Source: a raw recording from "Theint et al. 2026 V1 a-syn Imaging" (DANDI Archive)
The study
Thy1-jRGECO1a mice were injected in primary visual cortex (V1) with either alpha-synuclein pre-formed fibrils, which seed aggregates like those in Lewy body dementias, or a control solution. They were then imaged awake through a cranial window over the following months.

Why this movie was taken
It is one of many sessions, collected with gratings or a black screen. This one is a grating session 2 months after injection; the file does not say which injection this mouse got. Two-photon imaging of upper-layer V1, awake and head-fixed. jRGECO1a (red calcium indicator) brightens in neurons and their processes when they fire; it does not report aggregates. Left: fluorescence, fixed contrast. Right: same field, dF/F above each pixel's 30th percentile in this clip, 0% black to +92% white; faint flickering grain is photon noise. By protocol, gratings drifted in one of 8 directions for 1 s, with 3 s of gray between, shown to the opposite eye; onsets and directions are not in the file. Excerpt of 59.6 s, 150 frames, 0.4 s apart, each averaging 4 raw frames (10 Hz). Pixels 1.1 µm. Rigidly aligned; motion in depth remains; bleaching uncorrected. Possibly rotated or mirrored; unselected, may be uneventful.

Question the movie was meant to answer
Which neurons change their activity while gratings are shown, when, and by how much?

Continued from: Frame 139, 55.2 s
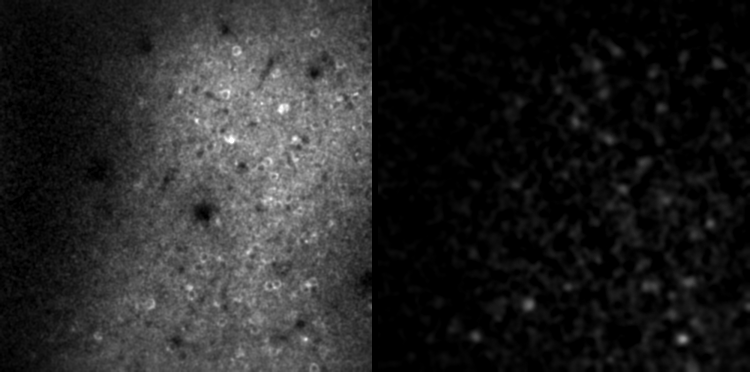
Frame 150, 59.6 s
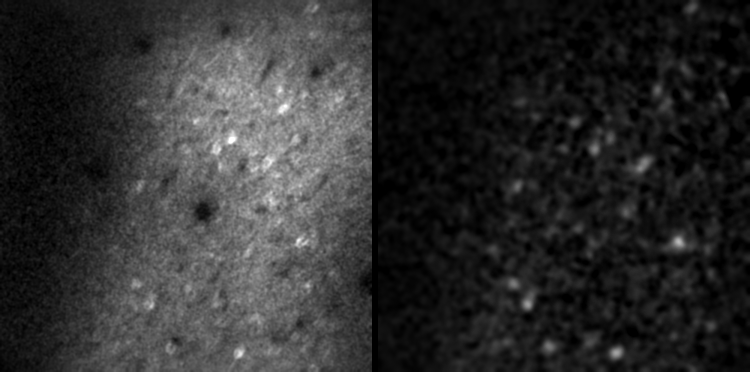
V1 goes through one more wave of shared drive, then a local burst, before the recording ends amid tissue movement. Neuropil is near baseline at 56.0 s, brightens broadly at 56.4–56.8 s and is low again by 57.6 s. Coming after the lifts near 48.4 and 52.8 s, this makes three waves about 4 s apart. Many earlier broad lifts, at 0.4, 4.4, 8.4, 16.0, 20.0, 28.0, 32.0, 36.0 and 40.8 s, fall near the same point of a 4 s cycle, so grating-driven input is likely. Other lifts break that rhythm, so it is not the only drive.

An upper-edge neuron, already a faint ring, brightens at 56.0 s before the shared lift, stays high at 56.8 s and is dimmer by 58.0 s, consistent with firing that outlasts one brief burst. The tissue smears at 57.2 s.

The clearest burst comes from a neuron in the central cluster. It is visible at 57.6 and 58.0 s, passes the display ceiling at 58.8 s and remains, much weaker, at 59.6 s. A lower neuron peaks with it at 59.2 s, and the field-side neuron peaks at 58.4 s, 4.0 s after its last burst.

The final diffuse lift is less certain: cells and vessels smear diagonally, so the mouse probably moved, and arousal-related input cannot be separated from motion.

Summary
Upper-layer V1 neurons receive thalamic and recurrent excitation, while inhibition keeps spiking sparse. Calcium enters with spikes and is then cleared, and jRGECO1a follows it closely: in Thy1-jRGECO1a mice the signal halves within about 110–180 ms after a visual response (PMC6181368). Throughout the movie, a few strongly active somata stood out against a neuropil signal that repeatedly rose and fell, probably reflecting pooled axonal and dendritic activity. Many broad lifts came close to one point of a 4 s cycle, at 0.4, 4.4, 8.4, 16.0, 20.0, 28.0, 32.0, 36.0, 40.8, 48.4, 52.8 and 56.8 s; others, such as 2.0, 13.6, 17.6, 29.6, 37.2 and 47.2 s, fell between. Quiet spells separated them, for example at 12.4, 21.2, 34.8 and 41.2 s. Different neurons led different waves, and some brightened while neuropil was low. Cells often appeared or vanished within 0.4 s, but the fine dark texture around them stayed in focus, so most of this turnover is probably spiking starting and stopping rather than tissue moving in depth; small shifts cannot be excluded. Movement smeared the field mainly at 5.2–6.4, 43.6–44.8, 57.2 and 59.6 s.

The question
The movie answers this in good part. Of 116 active somata, 38 repeated their activity on a 4.0 s cycle (p < 0.01 each, about one expected by chance). At most two did so at any other period tested from 2.8 to 5.2 s, and only 1 of 162 in a black-screen movie of the same mouse. The neuropil was also locked to 4 s, and cells were locked in four other grating movies. These are therefore probably grating responses. About half of the locked cells peaked with the neuropil lift, including the neuron beside the central cells (0.4, 20.8, 32.8, 48.4 and 52.4 s). Others peaked 1–3 s later in the cycle, such as the field-side neuron (34.4, 38.8, 42.4, 46.0, 54.4 and 58.4 s). Cells skipped many cycles, as direction preference would predict. Twenty cells reached about the +92% display ceiling; the median peak among these selected somata was about +54%. Which phase is grating onset, and each cell's preferred direction, still need stimulus times and more trials. Nothing here reveals a synuclein effect.

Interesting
First, the pattern of active cells resembled itself most after 32 s (mean correlation 0.12, against about zero at 28 and 36 s). Eight directions at 4 s each make 32 s, so the directions may have been shown in a fixed order and the cells may be direction-tuned. All five grating movies have a local peak there; the black-screen movie does not. Confidence is moderate. The stimulus log would settle it.

Second, several extra lifts (17.6, 29.6 and 37.2 s) followed a cycle-locked lift by 1.2–1.6 s, and some neurons brightened as neuropil fell (5.6–6.0 and 37.2–37.6 s). These could be responses to the 1 s grating switching off, later-firing cells with specific inputs, or arousal-linked fluctuations. Confidence is moderate that they occurred and low about their cause. Faster imaging with pupil, running and stimulus records would separate them.

Third, shared drive was sometimes regional: mainly in the upper field at 25.2–26.0 s, but stronger in the lower field at 2.0 and 47.2 s. This could reflect retinotopic input or local circuit differences, though uneven movement might contribute. Confidence is low. Retinotopic mapping with small stimuli, plus post-mortem alignment with any aggregates, would test it.

